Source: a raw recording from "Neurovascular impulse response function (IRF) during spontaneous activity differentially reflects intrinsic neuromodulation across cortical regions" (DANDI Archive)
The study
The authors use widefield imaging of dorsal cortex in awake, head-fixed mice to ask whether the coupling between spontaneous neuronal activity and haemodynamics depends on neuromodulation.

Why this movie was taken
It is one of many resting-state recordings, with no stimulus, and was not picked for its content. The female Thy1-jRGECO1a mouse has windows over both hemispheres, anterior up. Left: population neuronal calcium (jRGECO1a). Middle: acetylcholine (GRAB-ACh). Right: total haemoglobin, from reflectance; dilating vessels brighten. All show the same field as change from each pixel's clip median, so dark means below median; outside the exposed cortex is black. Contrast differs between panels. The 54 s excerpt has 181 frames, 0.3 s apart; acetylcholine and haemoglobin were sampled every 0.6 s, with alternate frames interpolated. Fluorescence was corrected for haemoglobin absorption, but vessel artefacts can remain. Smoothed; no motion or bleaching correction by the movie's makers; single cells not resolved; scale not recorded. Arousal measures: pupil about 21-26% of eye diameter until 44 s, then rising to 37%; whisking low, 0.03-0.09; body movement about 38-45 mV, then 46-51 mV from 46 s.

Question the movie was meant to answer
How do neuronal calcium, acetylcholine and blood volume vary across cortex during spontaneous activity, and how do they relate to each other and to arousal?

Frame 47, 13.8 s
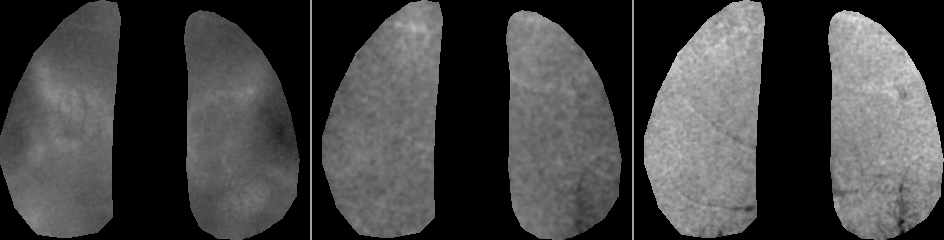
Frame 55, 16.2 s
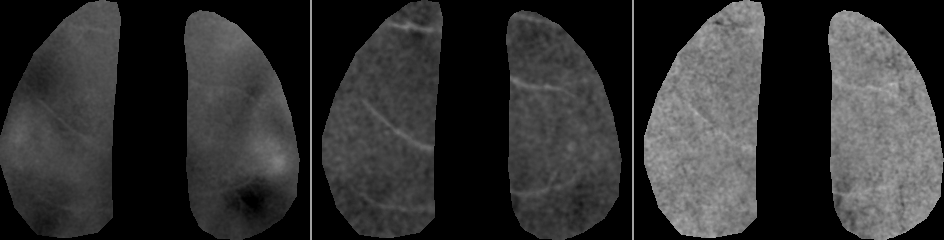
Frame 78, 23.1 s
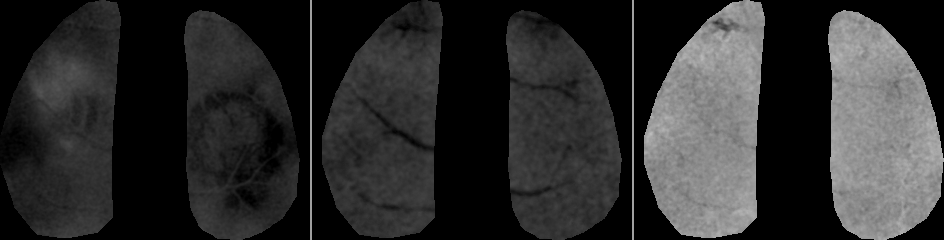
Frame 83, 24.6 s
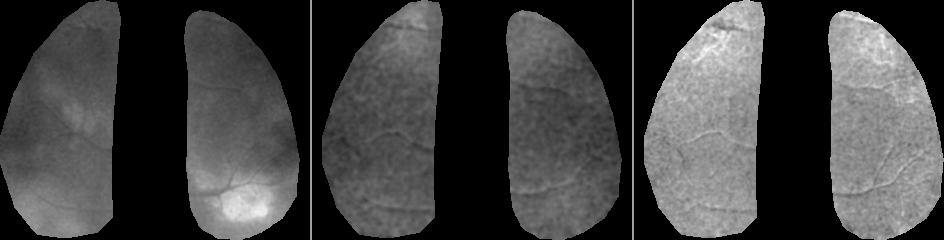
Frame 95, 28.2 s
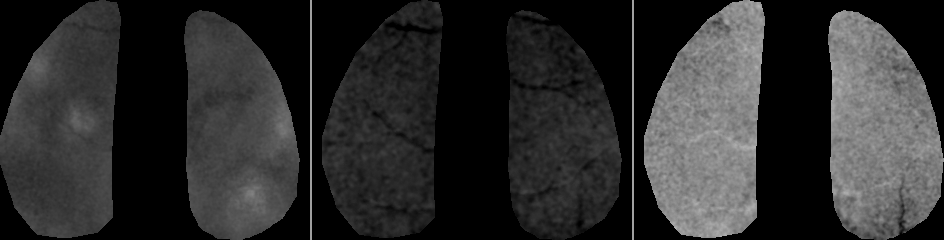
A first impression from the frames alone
Silence comes as discrete, recurring islands, like local OFF periods in an awake cortex. Seen: at 19.8 s several separate low-calcium islands lie along the right lateral margin and posterior cortex. At 29.1 s two sharply bounded islands, lateral and posterior, are far below median while tissue between them is much closer to it. The posterior island returns at nearly the same place many times. Established: synchronous OFF periods can be local, and have been described in drowsy or sleep-deprived awake animals. Inference: quiet wakefulness here may include local, area-bounded withdrawal of firing. The notes treat lows mainly as the aftermath of strong bursts, but at 12.3 s and 29.1 s no strong posterior burst came just before, so post-burst adaptation alone is a poor explanation.

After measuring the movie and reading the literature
Dark calcium patches recur; silence is not shown
In this resting mouse two patches of cortex dim briefly again and again, but in the two best examples that we measured the dimming is within each spot's usual range, and the picture is cut off at black, so it cannot show whether the cells fell silent.

Whether neurons fell silent cannot be tested here: there are no spikes or LFP, and the black floor hides how low the signal went. What can be seen is that patches of cortex dim repeatedly in this quiet mouse. Before arousal at 43.5 s a right posterior patch (probably visual) was below -4% in 31 of 145 frames, mostly single frames 0.3 s apart, and a right lateral patch (probably somatosensory) in 28 of 145, for up to 1.8 s at a time.

At the named frames the falls are not extreme. At 29.1 s the patches are 1.33 and 1.55 SD below median; at 19.8 s, called clearest, 0.54 and 0.80 SD. The presentation helps make them look deep. The reference median includes the arousal bout, which puts quiet frames 0.6-1.2% too low. The -6% floor takes in 27% and 58% of patch pixels at 29.1 s. The posterior outline follows a high-amplitude area that brightens in the same shape.

Gain-scaled low patches were as numerous (202) as in surrogates with the same covariance and clipping (205, range 177-235), and 0 of 6 movies had an excess at that threshold, though 1 of 6 did, marginally, at a lower one. This test is weak and missed 20-40 injected silent patches. A separate low mode, expected of ON/OFF switching, was absent in less clipped rings and left counterparts, but at the patch cores it is borderline (p = 0.02-0.19), where clipping itself piles up values.

The two hemispheres are linked beyond the global signal (partial correlation about 0.5), but events are not uniformly bilateral: the left partner was clearly low in 11 of 31 posterior and 14 of 28 lateral low frames, and near or above its median in 9 and 7.

The argument against post-burst adaptation is half right. At 29.1 s posterior cortex had been bright 0.6-0.9 s earlier; at 12.3 s it had not. Over all onsets preceding high activity was at chance, but a control shows this test can rarely detect such an effect, so adaptation stays open.

Vessels look lighter than the patches and blood volume differs little at onset, so a purely vascular cause is unlikely. Lateral lows were commoner at small pupil, one of two sites in one clip; posterior lows were not.

The nearest opened paper, PMC9876570, describes awake regional deactivation and doubts local down-states. The source article was not found. Nothing here needs more than ordinary fluctuation, and local OFF periods are neither shown nor excluded.

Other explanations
1. Local OFF periods in quiet wakefulness: about 12%. For: recurring patches, lateral lows up to 1.8 s, the borderline low mode at the cores, tissue between the patches above -0.5 SD in 15 of 31 posterior low frames (but 4 of 28 lateral), and more lateral lows at small pupil (rho -0.57, 21 bins, none of 20 circular shifts as strong). Against: no excess over surrogates, no low mode in less clipped tissue; posterior lows show no pupil relation (rho 0.15), and a generic local-low measure gave -0.33 here and -0.40 to +0.64 elsewhere. Power is low: 80 injected silent patches were detected in 67% of runs, 20-40 hardly ever; the mode test found a bistable control in 7%, 47% and 100% of runs at separations of 4, 6 and 8%.
2. Post-burst adaptation: about 10% as the main cause, effectively untested. Frame 98 followed posterior brightness. Low onsets followed high values in 14 of 20 (posterior) and 7 of 9 (lateral), against 71% by chance, but the same test found imposed post-burst troughs in only 10% and 22% of simulations.
3. Haemodynamic or vessel artefact: about 4%. Vessels cross the patches as lighter lines. HbT at posterior low onset differs by -0.10 uM (SD 0.79), at lateral by -0.32 (SD 0.78); calcium-HbT correlations 0.28 and 0.27. Uncorrected data were not available.
4. Pure gain or display artefact: about 4%. Rejected as a full account because relative lows survive scaling and patterns change from frame to frame.

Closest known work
PMC9876570 (passages opened), nearest: widefield voltage and glutamate imaging in awake mice; deactivation strongest in agranular retrosplenial cortex around ripples; discusses local awake down-states and cites evidence against them. Same: regional falls in awake mouse cortex and the same interpretive question. Differs: ripple-triggered averages, voltage, hippocampal LFP, another area. Left as new: single-event lateral and posterior calcium lows, shown here only as fluctuations.
PMC9722264 (passages opened): bimodal slow-wave versus persistent activity in widefield calcium, modelled by anaesthesia and sedation; says slow-wave-like activity can be rather local and may occur in awake rest. Differs: state.
PMC12632314 (passages opened): local OFF periods induced by optogenetics in awake mice; says noradrenergic block can trigger local OFF states. Differs: induced, and recorded with unit activity.
PMC5593855 (search abstract only): cites local off-states in awake rats (Vyazovskiy and colleagues). The original, tried as PMC3085007, was not available.
PMC4686423 (search abstract only): thalamic reticular activation gives local slow waves with neuronal silence.
Not available: PMC3928052 and PMC5206542.

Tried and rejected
Raw -4% and 1.8 SD patch counts were set aside: -6% is only about -1.66 SD at the posterior site, and those surrogates were unclipped. Replaced by upper-half gain, thresholds 1.0 and 1.4 and clipped surrogates; 99.4% of pixels can reach 1.4. Noradrenergic blockade gave slightly more lows at 1.0 (173 against 132-172) but not at 1.4 (110 against 95-151). The bimodality coefficient (0.45, 0.37) was set aside as insensitive to clipping, so an earlier statement that traces are unimodal was withdrawn. A lateral multimodality p of 0.01 came from one bright outlier; repeat runs without the top frames gave p = 0.02-0.05 at the core but 0.52 in the ring. Two-component fits were favoured at the posterior core by 4.2 and ring by 11.8 BIC units, and not at the lateral sites; the ring's skew of 1.18 can do this. A global-mean burst check found nothing. The generic pupil measure gave one p = 0.04 in six movies, positive in sign, treated as chance. Frames after 43.5 s were excluded. A check failed and was rerun as a check.

